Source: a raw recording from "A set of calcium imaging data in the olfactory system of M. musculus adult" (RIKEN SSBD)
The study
In vivo two-photon GCaMP imaging at several levels of the mouse olfactory system, comparing activity during nasal airflow (natural breathing, artificial sniffing or continuous flow) and during odors at several dilutions.

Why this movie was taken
It is one trial of a series on mechanosensory (airflow) responses, filming olfactory sensory neuron cell bodies in the epithelium. GCaMP (variant not recorded) brightens when calcium rises. Site and odor stimulus (identity unknown) are inferred from a folder name. Artificial sniffing, one cycle per 0.6 s, is also inferred. Stimulus times are not recorded; odor onset at about 49 s is inferred from other timing evidence in the series and is uncertain. Both panels show the same 509 x 24 µm strip, 0.66 µm per pixel. Top: fluorescence in gray, lightly smoothed. Bottom: dF/F against the 42-47 s mean, blurred by 3 µm: black no change, red +18%, yellow +48%, white +90% or more, blue -15%, cyan -30%. 282 frames, 0.106 s apart, each the mean of 3 scans, cover 30.0 to 59.8 s of a 60 s recording. There is no motion or bleaching correction, and airflow may move the tissue. The trial was not chosen for its content and may be uneventful.

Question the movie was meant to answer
Does calcium in the sensory neuron cell bodies change during artificial sniffing or the presumed odor, and if so when and where?

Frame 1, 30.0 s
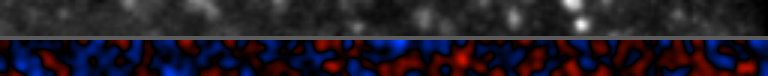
This strip of olfactory epithelium holds the cell bodies of sensory neurons, each of which normally sends a dendrite to the nasal surface and an axon to the olfactory bulb. From other work, each mature neuron expresses essentially one odorant receptor; odor binding at the cilia acts through Golf and adenylyl cyclase III to raise cAMP, which opens cation channels, and a calcium-activated chloride current adds to the depolarization. Spikes then open voltage-gated calcium channels, probably the main source of the somatic rise that GCaMP reports. Some of these neurons also respond to airflow pressure, apparently through the same cAMP cascade, so the trial asks whether sniffing alone, or the presumed odor later, raises somatic calcium.

At this moment, well before the inferred odor onset, the neurons show no distinct response. A few somata, including a close bright pair, stand out from dim neighbors, but brightness alone could reflect more GCaMP, higher resting calcium or better focus. Relative to the 42-47 s reference, calcium signal is a patchwork of small increases and decreases that do not outline particular cells, as noise or slight tissue movement would produce. If sniffing is already under way, one frame cannot reveal whether calcium follows its 0.6 s cycle.

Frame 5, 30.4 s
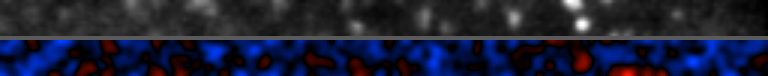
The neurons still show no convincing calcium response. Over these 0.4 s the strip as a whole drifts slightly below its reference, with decreases outweighing increases by the last two frames. So many cells dimming together this quickly would be surprising as a real fall in calcium, because each neuron has its own receptor and GCaMP usually takes hundreds of milliseconds to decay. A small shift in focus as the tissue moves, perhaps with airflow, is more likely.

Against that trend, the lower soma of the bright pair ends slightly above reference, and a patch at the strip's edge beside it brightens as faint spots appear there. The edge patch could be neighboring cells moving into view; the soma could be slightly more active or simply better focused. Neither rise is sustained yet, and the interval is shorter than one presumed 0.6 s sniff, so it cannot show whether either follows airflow.

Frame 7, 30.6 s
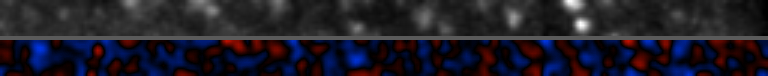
The neurons are back near their reference level without a calcium response having developed. The strip-wide dimming persists for one more frame, then largely lifts by 30.6 s, when small increases and decreases are again mixed across dim background and somata alike. A shared dip that reverses within a few tenths of a second favors the tissue shifting slightly and settling back over a coordinated calcium change in neurons with different receptors.

Both earlier candidates fail to hold. The edge patch has faded by 30.5 s, and the lower soma of the bright pair stays slightly above reference until then but is no longer distinct at 30.6 s. A spike-driven rise would probably have decayed more gradually, so brief displacement or noise is more likely for both. The dip and recovery span roughly one presumed 0.6 s sniff, but a single cycle cannot establish that airflow drives them.

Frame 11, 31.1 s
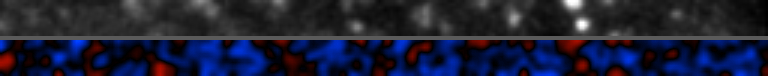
The neurons still give no clear calcium response, but the strip-wide dimming returns. Increases and decreases stay mixed through 30.8 s, then decreases dominate at 31.0 and 31.1 s, about 0.6 s after the earlier dip. That spacing matches the presumed sniff period, so airflow gently displacing the epithelium is now more plausible, though two dips cannot establish a rhythm.

The lower soma of the bright pair is again the exception. It sits near or slightly below reference at 30.7-30.8 s and rises above it at 31.0-31.1 s, with its upper neighbor joining by the last frame. This recurrence makes noise alone less likely than I suggested earlier. A tissue shift could bring these cells into better focus while others dim. Airflow-evoked calcium in these neurons remains possible, but the earlier rise disappeared within about 0.1 s, faster than GCaMP usually decays, which favors movement.

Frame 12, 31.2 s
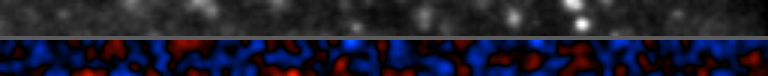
The neurons again show no distinct calcium response, and the strip-wide dimming eases within a single 0.1 s step. Small increases and decreases are mixed once more across somata and dim background. Neurons with different receptors would be unlikely to regain calcium together this fast, so slight tissue displacement remains the better explanation. The recovery comes about 0.6 s after the previous one, in keeping with the presumed sniff period, but this is still only a second cycle.

The bright pair remains slightly above reference, now as a weak, diffuse rise around both somata rather than distinct peaks. That modest persistence allows a small calcium signal, but does not separate it from a focus change. The strongest local change lies in dim tissue, where a small increase and a decrease sit beside a faint soma without matching its outline. Noise probably accounts for it, rather than that neuron firing.

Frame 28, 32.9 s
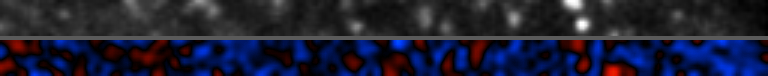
The neurons still show no sustained calcium response, and the tissue-movement explanation gains support. Decreases dominate at 31.7, 32.1-32.2 and 32.8-32.9 s, especially in the dim tissue beyond the bright pair, while increases and decreases are mixed in between. These dips follow the one at 31.1 s at steps of about 0.6 s with none missing, as expected if each presumed sniff gently displaces the epithelium, although no airflow record confirms it.

The lower soma of the bright pair moves the opposite way in every dip. It rises as a compact spot at 31.7 s (about +12%) and again at 32.1 s (+10%), and is back near or slightly below reference by 32.0 and 32.3 s. At 32.9 s its rise is weak and lopsided, while the edge patch beside it brightens again as faint spots reappear there. That recurrence makes noise less likely for the patch than I first suggested: cells probably slip in and out of view as the epithelium shifts. A brief calcium signal in the soma is not excluded.

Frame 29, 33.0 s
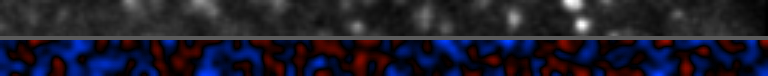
The neurons return to near their reference level without a distinct calcium response. The widespread dimming at 32.9 s largely lifts within one 0.1 s step, leaving weak increases and decreases mixed across somata and dim tissue. Even the dim region beyond the bright pair, where decreases had dominated, now holds small rises that match no cell outline. GCaMP in many separately tuned neurons would be unlikely to recover together this fast, so a slight tissue shift settling back still explains it best.

The strong rise at the edge patch also vanishes in this step, although faint spots remain there, which favors brief displacement over spike-driven calcium. The bright pair shows only weak, patchy increases nearby, with no sustained somatic rise. This recovery falls about 1.8 s after the one at 31.2 s, three presumed sniff cycles, and a dip occurred in each of those cycles, which makes airflow the likely driver of the movement.

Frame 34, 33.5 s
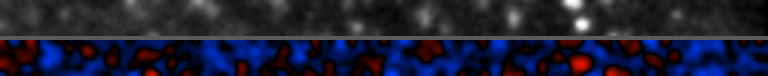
The strip now goes through a fuller movement-like cycle, and the bright pair runs opposite to its surroundings. Dim tissue gains slightly at 33.1-33.2 s as both bright somata drop below reference. Decreases then dominate from 33.3 to 33.5 s while the lower soma climbs to a compact peak, and the edge patch beside it brightens again. A small focus shift could do both, bringing these cells into the imaging plane as others leave it. A fall in calcium across many separately tuned neurons, timed to a rise in one, is harder to explain.

The dimming at 33.5 s follows the one at 32.9 s by 0.6 s, continuing the run of dips and strengthening the link to the presumed sniff cycle. The lower soma's recurring rises, around 31.1, 31.7, 32.1 and now 33.5 s, fit that spacing too. Airflow-evoked calcium could add to its signal, but the shared movement keeps the two from being separated here.

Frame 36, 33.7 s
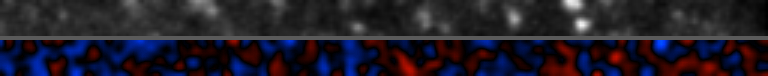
The neurons return toward reference without a sustained calcium response, completing the movement-like cycle. The lower soma of the bright pair loses its compact peak within one 0.1 s step, and the edge patch beside it fades at the same time. By 33.6 s the rise lies along the flank of the pair rather than on the lower soma, as a slight sideways or focal shift of the cell would produce. GCaMP still decaying after spikes should have left some signal on the soma, so its 33.5 s peak was probably mostly displacement.

Meanwhile the dim tissue beyond the pair goes from below to slightly above reference by 33.7 s, while the opposite end of the strip, farthest from the pair, stays mostly low. This uneven recovery suggests that the epithelium tilts or deforms slightly, though noise contributes. It comes about 0.6 s after the 33.0 s recovery, which fits the presumed sniff period without proving that airflow drives it.

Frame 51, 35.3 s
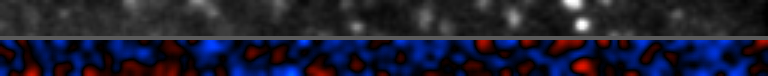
The neurons still give no clearly separable calcium response, but the opposite behavior of the bright pair and its surroundings recurs with each presumed sniff. Dim tissue beyond the pair falls below reference at 33.9-34.1, 34.6-34.7 and 35.1-35.3 s, and the lower soma rises weakly in the first of these dips, to about +10% in the second and +15% in the third. Between dips, as at 34.8 s, the dim tissue sits slightly above reference and the soma below it. A faint soma far from the pair does the reverse, rising at 34.8 s and falling below reference by 35.3 s. A slight shift in depth, bringing one cell into focus as another leaves it, explains these paired changes better than coordinated calcium changes.

The lower soma's latest rise lasts about 0.2 s, so a small added calcium signal remains possible. The 35.3 s state comes 1.8 s after the similar one at 33.5 s, with a dip in each of the cycles between, which strengthens the link to airflow although no airflow record confirms it.

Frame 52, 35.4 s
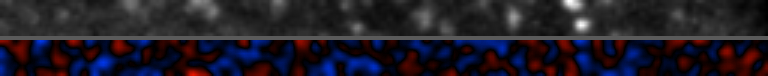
The neurons return to near reference without a sustained calcium response, repeating the fast recovery seen at 31.2, 33.0 and 33.6 s. Within one 0.1 s step, the widespread dimming gives way to mixed small increases and decreases. Dim tissue toward the far end of the strip, beyond the bright pair, goes from mostly below reference to patchy rises that match no clear soma. Such a quick shared recovery again favors the epithelium settling back over separately tuned neurons regaining calcium together.

The lower soma of the bright pair loses its compact rise in the same step, leaving only weak increases on its flank and a decrease on its other side. GCaMP reporting spikes should have faded more slowly, so the small added calcium signal I left open at 35.3 s now looks less likely. This recovery comes about 1.8 s after the one at 33.6 s, three presumed sniff cycles, which is compatible with airflow-driven movement but does not prove it.

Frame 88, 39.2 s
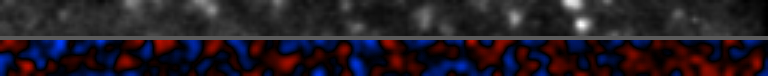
The neurons show no sustained calcium response over these 3.8 s, and the epithelium keeps moving at the presumed sniff rhythm. The lower soma of the bright pair makes a brief rise about every 0.6 s, at roughly 35.9, 36.5, 37.0, 37.6, 38.3 and 38.9 s, up to about +16%, and falls to or below reference between them. Dim tissue beyond the pair dips with each rise, by only a few percent. Each swing reverses within 0.1-0.2 s, so repeated displacement explains it better than calcium in the soma, which GCaMP would report with a slower decay.

A faint soma near the middle of the strip drops below reference at 37.3 s, is near it by 38.6 s and falls again at 39.2 s. Its low moments come when the bright soma is low too, so this cell probably loses focus in the same part of the cycle rather than losing calcium repeatedly.

The rhythm keeps a steady phase here. That regularity favors artificial sniffing over spontaneous movement, and any calcium change locked to each sniff would have to be smaller than these displacements or hidden in them.

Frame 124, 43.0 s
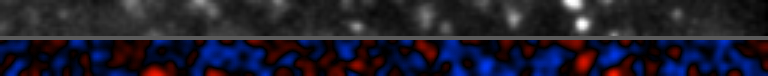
The neurons show no sustained calcium response before the presumed odor, and the opposing pattern attributed to movement continues with each presumed sniff. The lower soma of the bright pair rises briefly at about 39.4, 40.6, 41.1, 41.9, 42.4 and 43.0 s, by about 7-13%, with only a weak rise near 40.0 s, and drops to or below reference between most of them. Dim tissue beyond the pair falls a few percent below reference in the same moments. The faint mid-strip soma that was low at 39.2 s rises with the bright one at 39.4, 40.6-40.7 and 42.4 s, and by 43.0 s signal increases at two edge patches where faint cells appear. Cells slipping into focus as others leave fit this better than coordinated calcium changes.

The phase of these swings has stayed the same since 30 s, which strengthens the airflow link. The soma's rises at 42.4 and 43.0 s are separate events, since it falls about 8% below reference at 42.6 s, too quickly for GCaMP decay after spikes.

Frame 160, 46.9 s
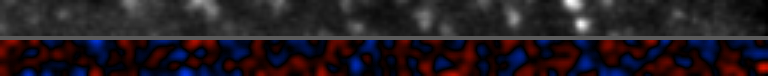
The neurons reach the end of the presumed pre-odor period without a distinct calcium response, while the sniff-paced opposing pattern goes on. The lower soma of the bright pair rises briefly at about 43.7, 44.1, 44.8, 45.5, 46.0 and 46.5 s, up to about +12%, and falls below reference between these rises, to about -8%. Dim tissue beyond the pair tends to move the other way, most clearly at 43.7 and 46.0 s, when it drops 3-4% below reference.

Each fall of the soma takes about 0.1-0.2 s and is followed by another rise in the next cycle, so it is not calcium clearing after a burst of spikes. A slight shift in depth with each presumed sniff remains the best explanation. Over these seconds no soma holds a rise through a whole cycle. These moments also fall within the reference period, so a steady airflow-evoked elevation would be built into the reference and could not be seen.

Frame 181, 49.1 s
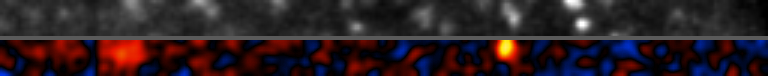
Two sites in the epithelium now brighten locally as the presumed odor arrives, the best candidates so far for calcium responses. The first begins at about 48.6 s on the flank of the dim soma next to the bright pair, at about +14%, well above its earlier fluctuations of a few percent. It grows in nearly every frame to roughly +50% by 49.1 s in a compact, cell-sized spot, where fluorescence also extends. A neighboring neuron, or part of that soma, is probably gaining calcium.

The other, weaker rise emerges at about 48.8-49.0 s and reaches 13-19% by 49.1 s. It spans about 30 µm of dim tissue, too wide for one soma: perhaps several or out-of-focus neurons, although its straight edge raises the possibility of an imaging artifact.

The sniff-paced movement continues unchanged before and during this onset: the lower bright soma rises at 47.3, 47.9 and 48.5 s and falls between, and a weak rise in the tissue beyond it at 47.6 s is part of the same cycle. The two new rises do not reverse with it. Sparse activation fits receptor-specific odor responses, but persistence must still exclude displacement.

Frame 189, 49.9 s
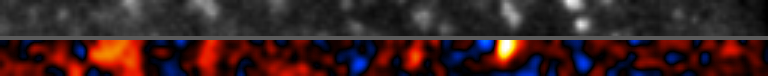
One neuron beside the dim soma next to the bright pair now shows the clearest calcium response so far. Its compact rise stays in place through every view from 49.1 to 49.9 s and grows from roughly +50% to about +90% or more at its core, reached by about 49.4-49.5 s. This persistence and build-up fit continuing spikes bringing in calcium faster than the cell clears it, as receptor-driven firing would.

The movement rhythm can now be separated from it: the lower soma of the bright pair dips at 49.2 s and again at 49.8-49.9 s, about one presumed sniff apart, while the responding neuron keeps its signal throughout. The broad dim patch also persists and strengthens from under +20% to about +30%. Its straight edge at 49.1 s does not stay fixed, so an artifact is less likely than I suggested, and several out-of-focus neurons may be responding.

Two weaker sites join them. A rise on a mid-strip soma's flank stays above its earlier fluctuations from about 49.4 s and reaches roughly +20%, and a streak near another soma emerges from about 49.7 s at about +14%. Odor is the likely cause, given its uncertain onset.

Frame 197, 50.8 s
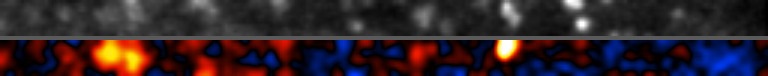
The calcium response now involves probably three neurons strongly and at least two sites weakly. The one beside the dim soma next to the bright pair holds about +90% or more at its core from 50.0 to 50.8 s. The change map saturates there, but the cell's own fluorescence keeps increasing, to an estimated +115-125%, so calcium entry still exceeds clearance.

The broad dim patch separates from 50.0 s into two cell-sized centers about 15 µm apart, which strengthen to roughly +50% with some fluctuation. They are therefore more likely two adjacent neurons than the diffuse group I suggested, although out-of-focus cells may add to the signal between them. A weaker rise on the mid-strip soma's flank holds at roughly 15-25%. The streak near another soma loses its shape, but signal near its end at the strip's edge persists at about 15-20%.

Dim tissue beyond the bright pair dips at 50.3 and 50.8 s, so movement probably continues, yet these sites stay elevated. Persistent, sparse activation fits odor-driven firing, with onset still uncertain.

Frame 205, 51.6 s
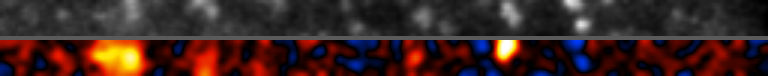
The responding neurons hold their calcium high for another 0.8 s while the tissue goes on moving around them. The neuron beside the dim soma next to the bright pair stays saturated at its core, and its fluorescence levels off from about 51 s at an estimated +130%, so calcium entry and clearance are now roughly balanced. Averaged over a sniff, the center nearer the bright pair rises from about +50% to above +60%, while its partner rises from the low forties to about +50%. Both climb together, so two distinct centers, rather than different time courses, are what suggest two neurons. The weaker rise on the mid-strip soma's flank is present in every view, making it a probable fourth responder. A rise at the strip's edge, between it and the two centers, is as strong, about +20%, and may be a cell partly out of view. A dim soma beyond the two centers is raised by about 15%.

Dim tissue at the far end beyond the bright pair is low at 50.8 and 51.3 s but recovers by 51.1 and 51.6 s, when the lower bright soma falls below reference. That roughly sniff-paced, opposing pattern fits movement, whereas the responders do not lose their signal with it. Sustained odor-driven firing remains the likeliest cause; GCaMP's slow decay could smooth over any bursts locked to sniffs.

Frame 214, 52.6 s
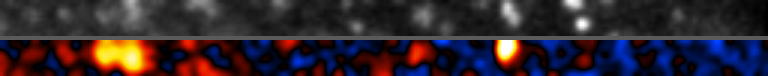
The strongest responder keeps its calcium high for another second, its core saturated in every view beside the dim soma, so odor-driven firing probably continues. The two adjacent centers also stay elevated. The one farther from the bright pair strengthens by 52.0 s to nearly match its partner, falls behind again at 52.3 s, and recovers by 52.6 s.

That swing, of about 10 percentage points, follows the tissue movement: at 51.6 and 52.3 s the lower bright soma is at or below reference and the far-end tissue is mixed or slightly raised, whereas at 52.1 and 52.6 s the far end is mostly low. Averaged over each sniff the center stays near +50%, so the swing is probably focus rather than bursts of firing, although a small sniff-linked calcium change could be mixed in.

The weaker rise on the mid-strip soma's flank persists near +20%, supporting a fourth responder. The rises at the strip's edge and near a dim soma beyond the two centers also hold through every cycle, at just under +20% and about +15%, so probably five or six cells respond, most of them weakly. None shows calcium clearly declining yet.

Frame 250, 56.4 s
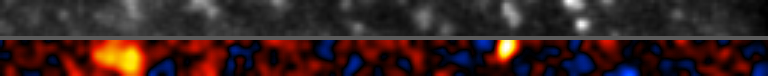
The strongest responder is starting to clear calcium. The neuron beside the dim soma next to the bright pair keeps its peak, an estimated +130%, until about 53.5 s; its saturated core then narrows from about 54 s and is much reduced by 56.4 s, when the cell is down to roughly +95%. The two adjacent centers also weaken, the one nearer the bright pair more, from about +65% to just above +50%, and the farther one from about +50% to the low forties. The mid-strip flank rise halves to about +10%. Fading odor drive, or adaptation through calcium feedback on the transduction cascade, could let clearance overtake entry.

The tissue keeps moving with each presumed sniff, and single views of the farther center swing with it, but averages over whole cycles still fall. The lower bright soma and the far-end tissue show no matching fall in those averages. The decline at the responding sites is therefore probably a real fall in calcium rather than focus drift or bleaching.

The rises at the strip's edge and near the dim soma beyond the two centers fade little, staying at about 10-15%.

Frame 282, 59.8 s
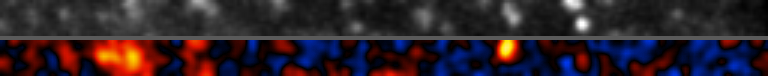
The responding neurons are clearing calcium, but slowly and incompletely by the end of the recording. The strongest, beside the dim soma next to the bright pair, falls steadily over these seconds from roughly +95% to just above +60% at its core, about half of its peak rise; brief near-saturated views up to about 58.7 s are fluctuations on that decline. Averaged over each sniff, the two adjacent centers also fall without recovering, from just above +50% to about +40% in the one nearer the bright pair and from the low forties to the low thirties in the other.

Movement and bleaching explain this poorly: the far-end tissue stays at reference and the lower bright soma is slightly raised, so the loss is confined to responding sites. Waning odor drive or adaptation is likelier. The mid-strip rise fades gradually to about +6%, while the weak rises at the strip's edge and near the dim soma beyond the two centers remain at about 12% and 7%.

Overall, these neurons show sustained, sparse calcium rises from about 48.6 s, consistent with odor, whereas no sniff-evoked calcium was separable from movement.

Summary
Each olfactory sensory neuron normally expresses one odorant receptor. Odor binding at its cilia raises cAMP, opens channels and drives spikes, and the resulting calcium entry brightens GCaMP in the soma. From 30 to about 48.5 s the neurons showed no sustained response. Much of the tissue dimmed by a few percent every 0.60 s, while the lower soma of the bright pair rose by about 7% on average and another faint soma fell. This rhythm kept the same phase to the end of the recording, so artificial sniffing very probably moved the epithelium slightly in depth.

From 48.6 s a few sites gained calcium. One neuron beside a dim soma reached +90% by about 49.4 s, leveled off near an estimated +130% from about 51 to 53.5 s, and fell to about +60% by 59.8 s. A broader patch resolved from 50.0 s into two centers about 15 µm apart, probably two neurons, peaking near +50% and +65% and ending in the low thirties and low forties. A mid-strip site and one at the strip's edge reached about +20%, and a dim soma beyond the two centers about +15%. The rises persisted through movement, as continued odor-driven firing would produce, while the bright pair and the tissue beyond it stayed near reference.

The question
The movie answers partly. Calcium very probably rises in one neuron from 48.6 s and in probably two adjacent ones from about 48.8-49.0 s, with weaker rises at about three more sites from 49.4-50.4 s. All are incompletely cleared at 59.8 s. In two other trials of the same strip, the same sites rose at nearly the same time, by nearly the same amount, so these are stimulus-locked responses rather than chance firing. Odor as the cause is still inferred: the onset time was itself estimated from signal timing in this series, and no trial without odor was available. The unchanged sniff-paced movement argues against a gross change in airflow at that moment.

For sniffing, no calcium response could be separated from movement. The swings are too fast and too opposed between cells. Before the odor the strongest responder changed by only about 0.3% either way over each sniff, and the two centers by about 1%, in step with the moving tissue. Small airflow responses are not excluded: GCaMP smooths 0.6 s cycles, a steady airflow-evoked elevation would be hidden in the 42-47 s reference, and no airflow-free period is identified.

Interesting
1. Two adjacent centers responded together. They could be neurons sharing a receptor, neurons with different receptors sensitive to the same odor, or parts of one out-of-focus structure. I am moderately confident that there are two cells. Volumetric imaging, an odor panel and later receptor identification could distinguish these.

2. Calcium stayed high for about 5 s, then fell by a third to a half over the next 6 s while presumed sniffing continued. This could mean odor ending with slow somatic clearance, lingering odor, or firing that adapts. I am confident of the decline, since non-responding cells and tissue did not share it, but not of its cause; odor offset is unknown. Recording spikes and odor concentration, with varied pulse lengths, would help.

3. The brightest somata showed no sustained rise during the presumed odor, whereas the strongest responder was dim beforehand. The bright pair may express receptors insensitive to this odor, have high resting calcium or contain excess GCaMP that blunts signaling. I am confident of the contrast, but not of the explanation. A calcium-insensitive reference fluorophore, other odors and forskolin, which raises cAMP directly, could test these.

